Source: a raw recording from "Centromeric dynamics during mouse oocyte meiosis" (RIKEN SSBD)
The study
The collection holds confocal time-lapses of mouse oocytes in meiosis, on SUMO, PIAS ligases (SUMO ligases), Sgo2 and PP2A at centromeres, and on centromeric cohesion.

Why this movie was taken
It is one of several recordings of oocytes expressing a dominant-negative PIAS tethered to kinetochores through CENP-C. By their names, some fusions carry a cleavable Rec8 fragment (Rec8f) and others a non-cleavable one (Rec8f(nc)), so the two can be compared. This oocyte has the cleavable version, mNeonGreen-PIAS(dn)-Rec8f-CENP-C. Left: fluorescence, a maximum projection of 10 planes 2.6 µm apart; green is mNeonGreen on the fusion, magenta is H2B-mCherry (chromosomes). Right: transmitted light, middle plane only. Field 30 µm, 0.119 µm per pixel. There are 145 frames, about 5.58 min apart, from 0 to 803.1 min; 15 are missing and black. The stage at the first frame is not recorded, and no treatment time is given. Whole-field jumps are probably the microscope re-centring. Contrast is fixed per channel for this movie, so a weak channel may show mostly background; bleaching is uncorrected. The recording was not chosen for what it shows and may be uneventful.

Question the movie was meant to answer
How do the chromosomes and the tethered fusion's signal behave over time in this oocyte, for comparison with the non-cleavable version?

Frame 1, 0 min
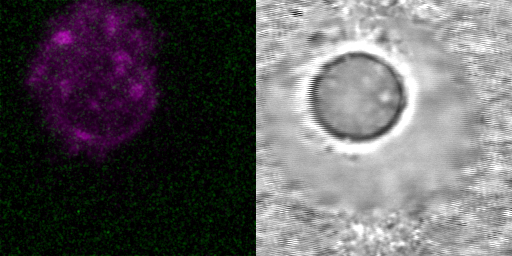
This fully grown mouse oocyte is still in prophase I arrest, with its nucleus, the germinal vesicle, intact. In transmitted light, smooth nucleoplasm is bounded by granular cytoplasm and holds one round, refractile nucleolus about 11 µm across. H2B-mCherry marks chromatin gathered around that nucleolus, with brighter clumps that are probably chromocentres, where pericentromeric heterochromatin clusters. This resembles the surrounded-nucleolus configuration, typical of oocytes competent to resume meiosis, although a projection cannot settle it.

Normally, CDK1 activation breaks down the nuclear envelope, bivalents condense, and a spindle aligns them over several hours. At anaphase I, separase cleaves Rec8 cohesin along the arms and homologues part, while Sgo2–PP2A keeps centromeric Rec8 dephosphorylated and uncleaved, so sister chromatids stay paired until meiosis II.

Here, CENP-C should carry dominant-negative PIAS to kinetochores, interfering with SUMO ligase activity there. The Rec8 fragment lies between mNeonGreen-PIAS(dn) and CENP-C, so separase cutting it should release the PIAS part, and its mNeonGreen, from kinetochores; the non-cleavable version should keep it there. Signal loss could thus report local cleavage as well as timing the release.

So far mNeonGreen shows no centromeric foci above background, so the fusion is probably still too scarce to detect.

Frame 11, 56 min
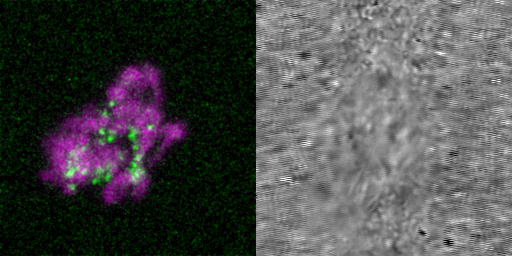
The oocyte has resumed meiosis: its germinal vesicle breaks down and its chromosomes condense. The nucleolus is slightly smaller and mottled by 28 min, then missing from the imaged plane by 39 min. A ring about 2–3 µm wide at 45 min may be its remnant. By 56 min the clear nucleoplasm has lost its boundary with the granular cytoplasm, as expected once CDK1 dismantles lamina and envelope. H2B-mCherry brightens and resolves into thick strands by 45 min, then draws into a tighter, irregular mass in which individual bivalents cannot be separated.

mNeonGreen foci appear on this chromatin at 45 min and are much brighter by 56 min, so the fusion is loading, probably at kinetochores through CENP-C. This abrupt onset around breakdown makes scarcity a weaker explanation for the earlier absence. Dilute cytoplasmic fusion may have gained access to centromeres, or CDK1 may have strengthened CENP-C binding; continuing synthesis could add to either.

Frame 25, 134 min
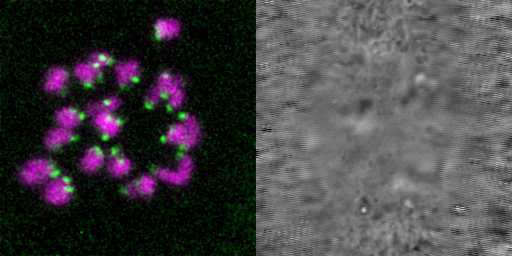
The oocyte is in prometaphase I: its chromosomes compact and separate into individual bodies, probably as microtubules assemble among them. By 84 min the crowded chromosomes are polarised, with most centromeres along one face and several arms pointing away. Smaller bodies then break from this mass, and by 134 min they are spread over about 20 µm, many surrounding chromosome-free spaces with their foci turned inward. In other mouse oocytes, the growing microtubule mass pushes bivalents to its surface with kinetochores facing in; that probably explains this layout, although no spindle is resolved here. At 95–106 min a few bodies carry foci at opposite ends, suggesting transient stretching between poles, but no stable metaphase plate has formed.

mNeonGreen now sits in compact spots at chromosome ends, where mouse telocentric centromeres lie, strengthening the kinetochore assignment. The spots remain bright, so there is no sign of the fusion being released, as expected while separase is still inhibited before anaphase.

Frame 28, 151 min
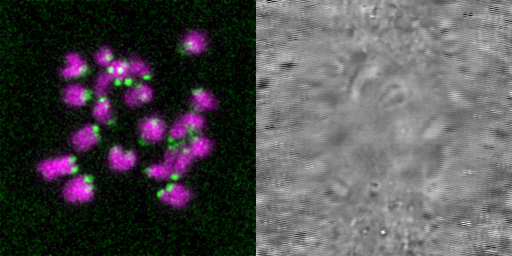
The oocyte remains in prometaphase I, with its bivalents still being repositioned rather than aligned. Between successive frames, the inner chromosomes change neighbours and turn, while one bivalent stays apart and two others keep to the opposite edge, even allowing for the shared drift of the field. The chromosome-free space seen at 134 min becomes less distinct as bodies regroup, and by 151 min several crowd together on one side. Short-lived microtubule contacts, motors and pushing by the growing spindle could explain this mixture of local movement without overall progress.

About 18–20 bodies can now be distinguished, close to the 20 bivalents expected in mouse, so homologues are probably still joined. Several carry two mNeonGreen foci on the same inward face, perhaps homologous centromeres not yet pulled toward opposite poles, although resolved sister centromeres or projection could look similar. Those foci remain bright and chromosome-bound, giving no sign of Rec8f cleavage.

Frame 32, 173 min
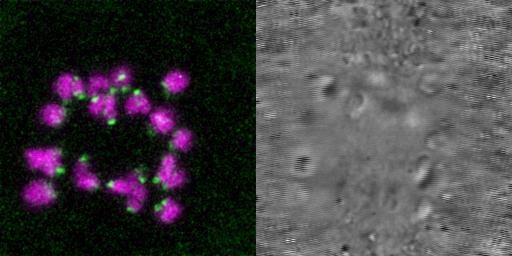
The bivalents are clearing the oocyte's central region and gathering into a ring, so prometaphase is now making organised progress. Inner bivalents still scattered at 151 min join the rim by 162 min, and by 173 min the chromosomes surround an empty area about 10 by 6 µm. Because the projection spans many planes, bivalents covering a whole sphere should also appear across its middle, so this layout favours a ring over a shell. It resembles the prometaphase belt known from other mouse oocytes, in which bivalents circle the young spindle before biorienting. The spindle is probably viewed roughly end-on here, with microtubules and chromosome-arm motors pushing bivalents outward, but it is unlabelled.

Many mNeonGreen foci face inward, toward the presumed microtubules. A few elongated or bent bodies carry foci at separate ends, possibly homologous centromeres under brief tension, although overlapping bivalents could mimic this. The foci remain bright and chromosome-bound, so the fusion shows no sign of release.

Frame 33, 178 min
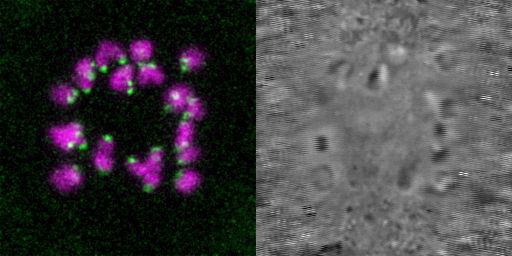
The bivalents hold the ring they reached by 173 min, so the belt outlasts one frame, while individual bivalents still turn and slide within it. After allowing for shared drift, the central space remains open and is slightly clearer. In transmitted light its interior is smooth and largely granule-free, as expected if a spindle excludes organelles there, though that is indirect evidence.

Along one flank, a forked chromosome mass opens into bodies lying end to end along the rim, while two neighbouring bivalents close up. On the opposite arc, a curved bivalent now presents two mNeonGreen foci at its inward-facing ends, and another carries two foci about 1 µm apart on its inner side. These are probably homologous centromeres facing the same microtubule mass, not yet drawn to opposite poles. One elongated body on the flank has foci toward both ends, but overlap could mimic stretching.

The foci stay bright and chromosome-bound, so the fusion remains tethered.

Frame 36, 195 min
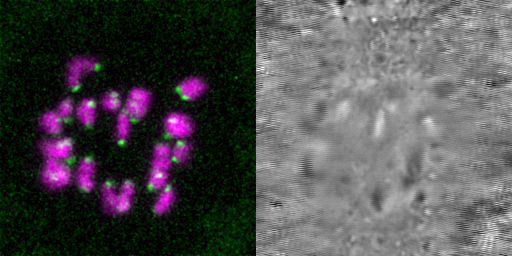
Some bivalents are probably starting to come under opposing spindle pull, while others still face inward. A slender bivalent carries mNeonGreen near both ends at 190 min, and by 195 min it reaches into the central space with a bright focus at its inner tip. Elongated bodies on both flanks also have foci toward opposite ends, and their long axes run roughly parallel. That shared direction, maintained over successive frames on one flank, suggests homologous centromeres drawn along a common axis, although end-to-end neighbours could mimic it. It also weakens my end-on reading at 173 min: the spindle axis probably lies closer to the image plane or is tilted.

Biorientation is far from complete. One V-shaped bivalent keeps both foci facing inward, and a curved one is left outside the belt as its neighbours move inward and the central space narrows. The foci remain chromosome-bound without clear loss, so Rec8f cleavage is still not evident.

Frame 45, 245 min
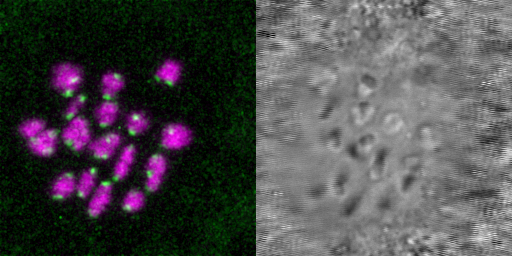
The bivalents have left the belt and entered the presumed spindle, and many now look bioriented. The central space is still open at 201 min; by 212 min elongated bivalents cross it, and it stays occupied. They also appear in the transmitted-light middle plane, within the smooth zone, so projection alone cannot explain the filling.

From 223 min, several slender bivalents lie nearly parallel with mNeonGreen at opposite ends, as expected when microtubules pull homologous centromeres poleward while chiasmata hold the homologues together. This strengthens the case for a spindle axis near the image plane. The curved outlying bivalent straightens by 223 min and has probably joined the others by 245 min.

Alignment lags behind: bivalents remain scattered along the shared axis without a plate, probably because attachments are still being corrected and pulls are unequal. One bivalent stays apart, both foci facing inward, so it probably lacks opposing attachments. The foci remain bright on chromosomes, with no sign of Rec8f cleavage.

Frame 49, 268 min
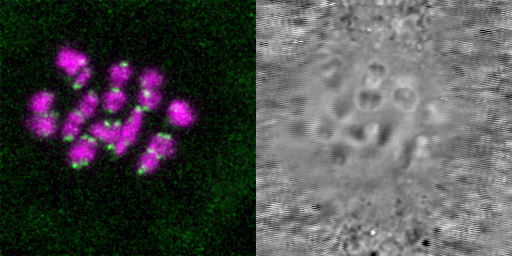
The bivalents begin to congress toward the spindle's middle, progress that was lacking at 245 min. Their spread along the presumed spindle axis stays at about 18–19 µm until 257 min, then shortens to roughly 15 µm by 268 min as both ends draw in. Slender bivalents that lay end to end at 251 min slide alongside one another, consistent with chromosomes being moved individually toward a shared equator.

The bivalent left apart at 245 min stays out until 257 min, then travels about 5 µm and reaches its nearest neighbour by 268 min. Its mNeonGreen foci face the group before it moves, so its kinetochores were probably carried along spindle microtubules, perhaps by CENP-E, although polar pushing on its arms could contribute. Joining the group does not show that it has bioriented.

There is still no plate. One broad body now shows paired foci at both ends, either resolved sister centromeres or two overlapping bivalents. Foci remain chromosome-bound, giving no evidence of Rec8f cleavage.

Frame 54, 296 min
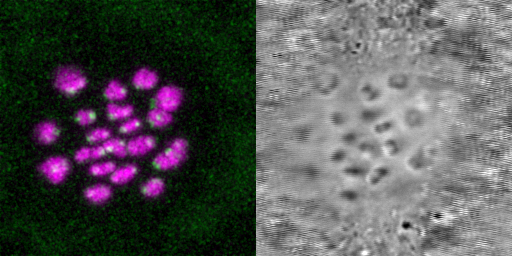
The oocyte is sorting its bivalents into a loose equatorial array while the presumed spindle axis changes direction. Slender bivalents with mNeonGreen toward opposite ends turn together, their shared axis swinging by roughly 40° between 279 and 296 min. The outlying bivalents do not swing the same way, so the spindle probably rotates or tilts and carries its attached bivalents, rather than the whole oocyte rolling.

By 296 min, about 18–21 bodies are distinguishable, so homologues are still joined. Slender bivalents lie side by side in a column across their shared axis, a possible early plate. Rounder ones flank it; the most isolated keeps both foci facing the group, so it probably still lacks opposing attachments, though end-on views could also look round.

The group again spans about 18 µm, so the narrowing at 268 min was not sustained congression. Some foci look fainter, but they remain on chromosomes; bleaching or focus could explain this without Rec8f cleavage.

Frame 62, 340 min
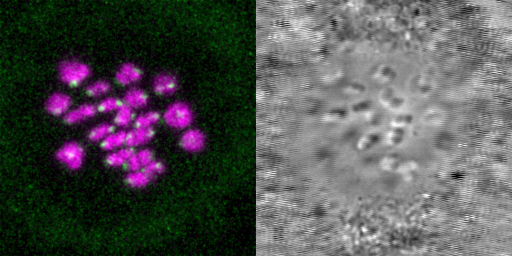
The oocyte is bringing its bioriented bivalents closer together, leaving others outside. The slender bivalents, with mNeonGreen toward opposite ends, keep a shared axis apart from slight rocking. A gap that still divides them at 323 min closes by 340 min, giving a denser, oblique column across that axis. This supports the early plate proposed at 296 min, though its edges remain ragged. Some foci project beyond the chromatin from 318 min, as expected if kinetochore pull stretches the centromere region.

About six rounder bivalents stay on the two flanks, three on each, so the whole group still spans 18–19 µm. Several keep foci facing the group, and most look blurred in transmitted light, so they lie off the middle plane, probably near the spindle's surface or ends without stable opposing attachments. A broad flank body at 296 min separates into two by 312 min, so it was probably two overlapping bivalents.

The fusion remains chromosome-bound, with no sign of Rec8f cleavage.

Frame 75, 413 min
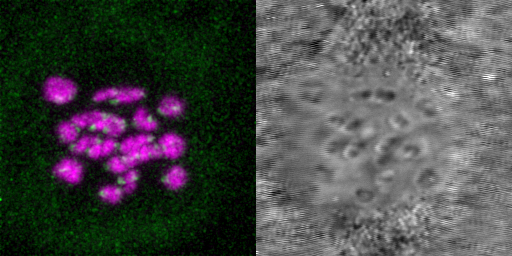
The oocyte keeps its bioriented core but makes little headway with the bivalents outside it, so it is still in prometaphase I about six hours after nuclear breakdown. Six rounder bivalents flank the core, three toward each presumed pole. They persist through 402 min, many with mNeonGreen facing the core, as expected if their kinetochores face the spindle without stable opposing attachments.

The whole group narrows from about 19 to 17 µm by 390 min, then stalls. By 413 min the middle bivalent on one flank reaches the core, perhaps by sliding along microtubules. Meanwhile core bivalents keep changing neighbours, and the neat parallel stacks of 379–390 min become ragged again.

In many mouse oocytes alignment is more advanced by this time, but without controls I cannot blame the fusion. Several foci look fainter and flicker, probably from bleaching, focus or turning; homologues stay joined, so separase-driven Rec8f cleavage is not indicated.

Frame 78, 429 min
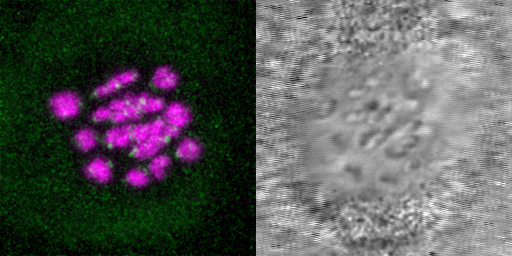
The bivalents and presumed spindle turn together, but the oocyte still does not bring its outlying bivalents into the plate. The slender core bivalents tilt and the flank bivalents swing with them by roughly 20°, mostly from 418 to 429 min. Unlike at 279–296 min, the outliers share the turn, so they are probably now linked to the spindle. The granular cytoplasm on either side does not clearly rotate, which favours a turning spindle over a rolling oocyte.

Contact with the core is reversible: one middle flank bivalent that touches it at 413 min stands apart from 418 min onward, so the gain I noted was not secure. Its opposite counterpart stays against the core, where bivalents regroup into dense, nearly parallel bands. Most other flank bivalents remain round with mNeonGreen facing inward, so stable opposing attachment is still doubtful.

Foci look fainter at 429 min after brighter views at 424 min; this is probably turning or focus, as homologues show no separation.

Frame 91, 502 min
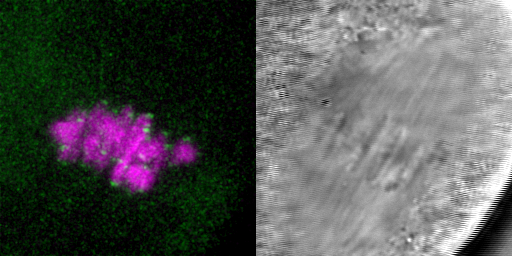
The oocyte finally aligns its bivalents into a metaphase I plate, about seven hours after nuclear breakdown. Most outliers move in between 441 and 468 min, and the group shortens along its axis from about 17 to 10 µm, probably because their kinetochores gain opposing attachments. By 480 min slender bivalents stand side by side with mNeonGreen on both faces of the plate. The stall at 413–429 min was therefore a delay, not a lasting failure. The plate stays ragged, and one bivalent remains at its edge by 502 min, though near the equator.

Fine fibres in transmitted light, clear by 468 min, run parallel to the bivalents and turn with them, giving the best evidence yet for the spindle and its axis near the image plane. This axis swings by roughly 50° by 480 min, then partly back. The oocyte's edge also comes a few micrometres nearer the plate, perhaps early actin-driven spindle migration, although a focus shift could contribute.

Foci are faint but chromosome-bound and homologues stay joined, so Rec8f cleavage is still not indicated.

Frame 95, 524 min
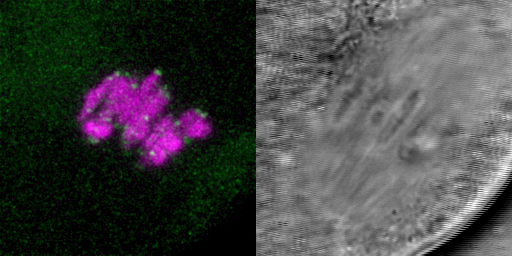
The oocyte holds metaphase I, with its bivalents under opposing pull but still individually mobile, nearly eight hours after nuclear breakdown. By 519 min slender bivalents stand in neat parallel rows with mNeonGreen at both ends, probably stretched between kinetochore fibres. By 524 min the rows are less even: one bivalent juts toward a pole and a notch divides the plate, so pulls are probably still being balanced. Transmitted light shows rod-like bivalents lying along the spindle fibres.

The bivalent left at the plate's edge has drawn close to its neighbours, and that edge group now carries foci on both poleward sides, suggesting opposing attachment, although overlap could mimic it.

The spindle axis runs roughly parallel to the nearest visible cortex. Because mouse spindles usually migrate with one pole leading, this weakens my suggestion at 502 min of migration toward that edge.

No homologues part and faint foci persist on chromosomes, so anaphase and Rec8f cleavage are still not evident.

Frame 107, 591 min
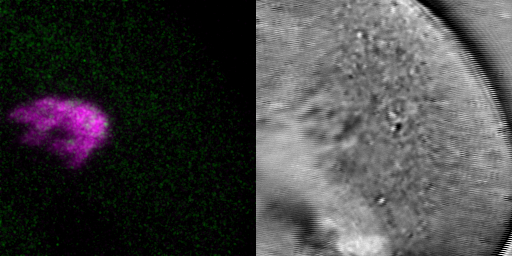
The oocyte parts its homologues in anaphase I and goes straight into cytokinesis, about 8.6 hours after nuclear breakdown. At 558 min bivalents still span the plate. By 563 min the plate has split into two ragged sets: mNeonGreen foci lead on the outer faces, about 15 µm apart, and arms trail between them, as expected when kinetochore pull and spindle elongation separate homologues. The bivalents at one edge of the plate lag near the middle. By 574 min both sets are still visible, at least 22 µm apart, and a deep furrow and a thin boundary run between them. The remaining set then compacts and by 591 min curves into a crescent, its hollow toward the furrow region.

The lobe holding this set is broad, perhaps because the spindle divided while lying along the cortex, but I cannot tell whether it is the oocyte or an unusually large polar body.

Parting homologues imply active separase. The foci survive the split itself, lose roughly half their contrast by 574 min, then remain weak but visible through 591 min. Rec8f cleavage could contribute, but non-cleavable fusion dims similarly at anaphase in two other oocytes, so changing depth and orientation probably matter too.

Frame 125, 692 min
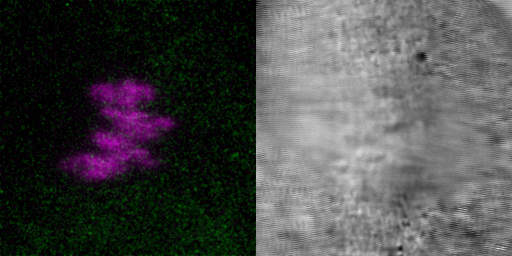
The oocyte goes from anaphase I into prometaphase II without visibly rebuilding a nucleus. Chromosomes stay compact until 625 min, open into a U around a smooth zone by 641 min, and by 658 min disperse over about 20 µm, with several separate bodies facing a dense band across a clear space. That layout suggests new microtubules pushing them apart, as in the earlier belt. They regroup by 675 min, and by 692 min form a ragged column about 12 µm long, crossing faint spindle-like fibres in transmitted light, probably an early metaphase II plate. Continued condensation fits CDK1 reactivation.

At 653 min a second H2B-mCherry mass appears outside the cortex, probably the other homologue set in the sister cell. Spindle assembly in broad cytoplasm makes the followed cell more likely the oocyte, though re-centring complicates tracking.

Weak mNeonGreen lines the convex, presumed poleward side of the crescent and U through about 653 min, some 90 min after anaphase began. It then sinks into background as the chromosomes disperse and is gone by about 680 min. Separase is active only briefly in mouse oocytes (PMC12436617), so cleavage at anaphase I alone does not readily explain so late a fade; bleaching, exchange and decompaction also contribute. Sister pairing is unresolved.

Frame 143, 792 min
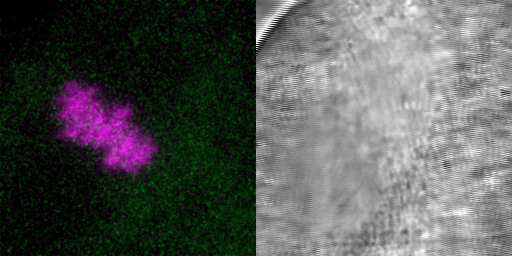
The oocyte completes its metaphase II plate and appears to hold it, with no sign of sister chromatids parting. Between 692 and 725 min the chromosomes' spread along the spindle axis shortens from about 12 to 7–8 µm as protruding bodies draw in. Later single protrusions come and go, so attachments are probably still adjusting. The stable plate favours sister chromatids remaining paired, since single chromatids usually cannot biorient stably, although individual pairs are unresolved. In mouse oocytes, Emi2 restrains APC/C at this stage until fertilisation; that probably maintains the arrest here.

From 742 to 775 min the plate swings by roughly 45°, and the smooth, fibrous spindle zone turns with it. Its axis ends roughly parallel to the nearest visible cortex, as is usual in mouse metaphase II, but a rolling oocyte is not excluded.

No persistent mNeonGreen foci return to the chromosomes. This lasting loss cannot be credited to Rec8f cleavage alone: two other oocytes with the same cleavable fusion keep weak foci in metaphase II, as do two with the non-cleavable one. Low expression, bleaching or turnover may have tipped this oocyte below detection. Faint haze in the cytoplasm could be released fusion or autofluorescence.

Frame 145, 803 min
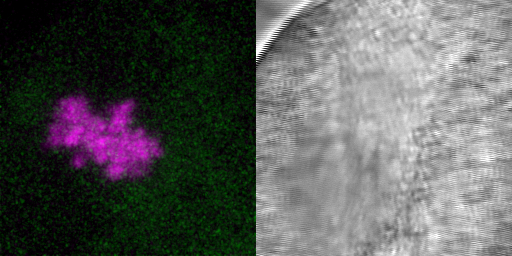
The oocyte remains in metaphase II, but its plate loosens slightly as the movie ends. One body on a poleward face, a short bump at 792 min, lengthens through 798 and 803 min, and by 803 min a small body sits just off the opposite face. The chromosomes' spread along the spindle axis grows from about 7 to 9 µm, while the plate tilts by roughly 15–20°, mostly in the last 5 min. Shifting microtubule pulls, or a turn in depth that exposes hidden arms, probably explain this. The small body could be a single chromatid, but one frame cannot show that. The plate is thus less steady than I said at 792 min, which weakens it as evidence for intact sister pairing, yet two chromatid sets do not form, so anaphase II is not evident.

No mNeonGreen foci return. The haze is weaker around the chromosomes and smooth spindle zone, as expected for autofluorescent organelles excluded from the spindle, so it gives little support for released fusion.

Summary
Meiosis I parts homologues while sister chromatids stay paired; separase cuts arm cohesin as centromeric Rec8 is protected. This oocyte begins in prophase arrest with an intact germinal vesicle. The vesicle breaks down at about 39–56 min, chromosomes condense, and the fusion's mNeonGreen appears at centromeres from 45 min. Bivalents form a belt with centromeres facing inward by 173–178 min, then enter the presumed spindle at 201–245 min, where many look bioriented. Several outliers delay alignment until 441–480 min, when a ragged metaphase I plate forms. Anaphase I begins between 558 and 563 min: two sets are parting at 563 min and lie at least 22 µm apart, with a furrow between them, at 574 min. Without visibly rebuilding a nucleus, the oocyte disperses its chromosomes by 658 min, regroups them by 692 min and forms a metaphase II plate by 725 min. It probably arrests there. The plate loosens slightly by 803 min, but no anaphase II is evident.

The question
Partly answered. The chromosomes complete meiosis I, after slow alignment, and reach metaphase II. Foci are brightest at 106–160 min and lose about half their contrast before anaphase, with homologues still joined, so bleaching or turnover contributes. They survive the first parting (563 min), drop by about half by 574 min, persist weakly to about 653 min and are gone by 680 min. Separase cutting Rec8f could explain part of this, but other oocytes argue against reading it as clean release. Two with the non-cleavable fusion also dim at anaphase. In metaphase II, two cleavable oocytes keep roughly 40–45% of their pre-anaphase focus contrast and two non-cleavable ones 46–52%, while this one keeps almost none. The complete loss is therefore peculiar to this oocyte, and these few recordings do not separate the constructs. Sister pairing is unresolved.

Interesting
1. Weak foci outlast anaphase onset by about 90 min here, and cleavable siblings keep foci into metaphase II, although separase is active only briefly (PMC12436617). Sgo2–PP2A may protect Rec8f near kinetochores, or part of the fusion may escape cleavage. Confidence is low, because the foci are near background. Test: unprojected focus decay with a bleaching control, a phosphomimetic Rec8f, and Sgo2 depletion.

2. Six bivalents flank the core at 340–413 min, many with centromeres facing it, and alignment takes about seven hours. Anaphase comes about 8.6 h after the fusion loads, against 7.8–8.2 h in two cleavable and roughly 6.4–7 h in two non-cleavable oocytes. Reduced SUMO ligase activity might slow correction of attachments, but these differences are too few to interpret and no recording lacks the fusion. Test: compare uninjected oocytes, CENP-C alone and ligase-active PIAS, and score cold-stable kinetochore fibres.

3. The metaphase I spindle lies roughly parallel to the nearest visible cortex at 524 min, and the furrow at 574 min leaves a broad lobe. In other mouse oocytes, spindles dividing at the cortex without a perpendicular turn or protrusion cleave almost symmetrically (PMC6168559), so a large polar body is plausible. Confidence is low, as the field is too small to show both cells. Test: image whole oocytes with tubulin and actin markers and measure polar body size.

